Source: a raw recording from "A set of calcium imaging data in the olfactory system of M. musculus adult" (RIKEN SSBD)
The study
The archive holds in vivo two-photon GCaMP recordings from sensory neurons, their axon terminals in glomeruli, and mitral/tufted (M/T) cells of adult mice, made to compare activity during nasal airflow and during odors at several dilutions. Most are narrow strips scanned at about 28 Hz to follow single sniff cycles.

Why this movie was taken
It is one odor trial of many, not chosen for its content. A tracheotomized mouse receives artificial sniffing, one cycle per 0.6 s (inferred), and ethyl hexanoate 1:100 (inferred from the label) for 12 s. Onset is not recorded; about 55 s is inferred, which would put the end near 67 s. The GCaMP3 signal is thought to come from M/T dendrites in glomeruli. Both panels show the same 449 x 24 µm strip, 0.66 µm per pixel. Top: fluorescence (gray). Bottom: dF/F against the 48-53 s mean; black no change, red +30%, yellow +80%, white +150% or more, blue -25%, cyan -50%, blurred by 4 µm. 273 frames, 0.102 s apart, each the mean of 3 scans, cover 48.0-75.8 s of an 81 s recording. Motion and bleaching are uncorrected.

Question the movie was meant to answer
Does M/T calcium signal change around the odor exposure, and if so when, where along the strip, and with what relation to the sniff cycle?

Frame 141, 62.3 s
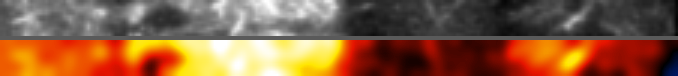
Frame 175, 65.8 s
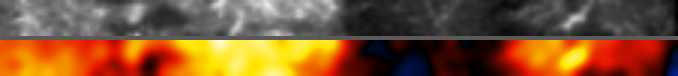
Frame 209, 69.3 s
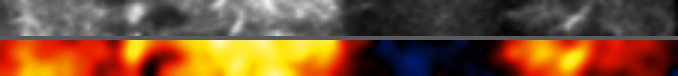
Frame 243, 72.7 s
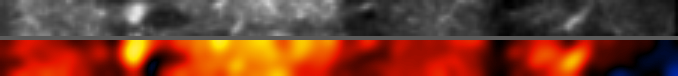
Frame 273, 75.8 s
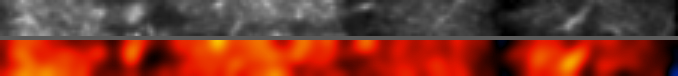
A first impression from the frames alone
The sniff phase of one tuft group stays reversed seconds after the odor, although it was in phase with its surroundings before. Seen: before odor all stretches rise and fall together. From about 71.8 s the middle tufts and the tufts beyond the gap alternate: middle low and far tufts raised at 71.8 and 74.2 s, the reverse at 72.5-73.3 and 75.0 s. The notes measured a shift of nearly half a cycle in the middle tufts, a swing about twice the pre-odor size, and the same pattern in three other trials. Opposite swings exclude one shared light or focus change. Known: airflow alone drives sensory neurons and M/T cells. Inference: 12 s of odor leaves a lasting change in how this glomerulus converts airflow into M/T calcium, for example inhibition now dominating the early sniff, or receptor currents still recovering. A phase after-effect that outlives the rate response could act as a short-lived trace of the odor; I do not know whether this has been described.

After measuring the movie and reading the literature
Sniff rhythm stays flipped after the smell ends
In one mouse smelling ethyl hexanoate, two neighbouring olfactory bulb regions that had pulsed in step with those beside them switched to nearly opposite timing about two seconds after the odor began, and in four of four trials kept it for at least eight seconds after its inferred end.

What cannot be tested comes first: there is no odor-free trial, airflow or odor trace, sensory-axon recording, or frame after 75.8 s here. Cause and time to recovery are open, and all four trials are one field in one mouse.

The reported reversal is real. Before odor every stretch follows the 0.6 s artificial sniff together: the middle tufts oppose the process and far tufts in 0 of 40 cycles. After the inferred odor end they oppose them in 44 of 44 cycles over four trials. The phase difference at 71.5-75.8 s is about half a cycle in each, while 3 s windows before odor scatter by no more than 0.043 cycle. In-plane motion is about a hundred times too small, leak subtraction leaves the shift, and opposite signs in one image exclude shared light. Averaging three scans cannot create it, since the same averaging gives no shift before odor.

The description needs changing. The reversal starts within about 2 s of odor onset. The bright stretch does it too, in 43 of 44 post-odor cycles, with a smaller own shift. The process moves the other way by about 0.2 cycle and mostly returns; the far tufts return only in part. The doubled swing appears only as the middle mean rises again to about 1.6 times baseline.

Cause is inferred. The middle tufts hold nearly one phase during and after odor, about 0.4 cycle from their own start. The economical reading, about 50%, is that an odor-evoked phase shift has not relaxed, because odorant lingers or adapted input recovers slowly. Still-raised means and the late rise fit this. Three results do not. The bright rhythm drops about threefold near odor end while the middle rhythm does not change visibly. The left stretch relaxes while the middle does not. In the two of four trials whose middle mean reaches baseline, the shift remains +0.41 and +0.44 cycle. A circuit after-effect therefore keeps about 38%. Because each trial begins in phase, the state resets.

Nearest opened paper: PMC13066794 reports inverted, long-lasting post-odor activity in mouse M/T dendrites, without sniff phase in the passages read. PMC4585128 ascribes long glomerular adaptation to the periphery. What is left as new is persistence of a shifted phase. Iwata et al. 2017, the probable source, and PMC3761593 could not be read, so absence in print is not established. I class it as a new case of a known kind.

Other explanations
1. After-effect made within the bulb (early-sniff inhibition, persistent or feedback activity), about 38%. For: full shift at mean at or below baseline in 2 of 4 trials, and no step in middle rhythm at odor end in 4 of 4; persistent inverted post-odor M/T activity is published (PMC13066794). Against: in the other 2 of 4 trials (6, 9) the smoothed mean never reaches baseline; phase is set during odor; the middle mean is rising again when the swing doubles; no inhibition or axon data. 2. Mixture change: suppressed airflow response unmasks opposite-phase processes in the same stretch, about 10%. For: ROIs pool many dendrites. Against: left and right halves of the middle stretch agree within 0.04 cycle in the three trials printed. 3. Motion, focus, light, scatter, about 2%. Against: motion predicts about 0.1%; opposite signs in one image exclude shared light or gain; leak subtraction does not remove it. Local axial motion is not measured. 4. Pump timing change: cannot flip one stretch against another; frequency is stable.

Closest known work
Nearest opened: PMC13066794 (passages). Same: mouse M/T dendrites in glomeruli, two-photon; activity after odor is inverted relative to the odor response and odor stays decodable for tens of seconds. Differs: awake, GCaMP6f, response level; no sniff-phase measure in the passages read. Left as new: persistence of a shifted sniff phase after odor, in two adjacent stretches of one mouse. PMC4585128 (opened, passages): 30 s odor reduces glomerular responses for minutes, ascribed to peripheral adaptation; size, not phase. PMC7378796 (opened, passages): sniff-locking of sensory neurons, mitral and tufted cells, odor-evoked phase advance; no post-odor phase in passages read. PMC8059884 (opened, passages): some glutamate signals return slowly after odor offset; no post-odor phase in passages read. PMC3432043 (opened, passages): respiration-related discharge patterns; no post-odor result in passages read. Not opened: Iwata et al. 2017 (not in collection); PMC3761593 Patterson et al. 2013 'odor afterimage' (not in open collection), known here by title only.

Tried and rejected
Saturation, repeated frames, in-plane motion, leak from the bright neighbour, shared light, trend-fit artefact and chance phase scatter were tested and do not explain it. Raw-data handling: 3-scan averaging gives 0.102 s samples, about six per sniff, so timing is coarse but a 0.25-0.3 s shift is well resolved, and the same averaging before odor gives no shift; 8-bit gray with gamma was inverted, and the color panel was not used; unsubtracted detector offset affects percentages, not phase; the strip and the 75.8 s cut hide neighbouring tissue and the recovery. AGAINST my reading or corrected: my first version said mean was at or near baseline in all four trials, but it reaches baseline in two; own shift shrinks slightly after odor (0.415-0.454 to 0.375-0.403), so relaxation may have begun; bright relaxes partly at offset; middle rhythm shows no step at odor end. First motion run failed, replaced by a check. Printed output for trial 9 in a check was cut off after the phase series for the process. One mouse, one field.

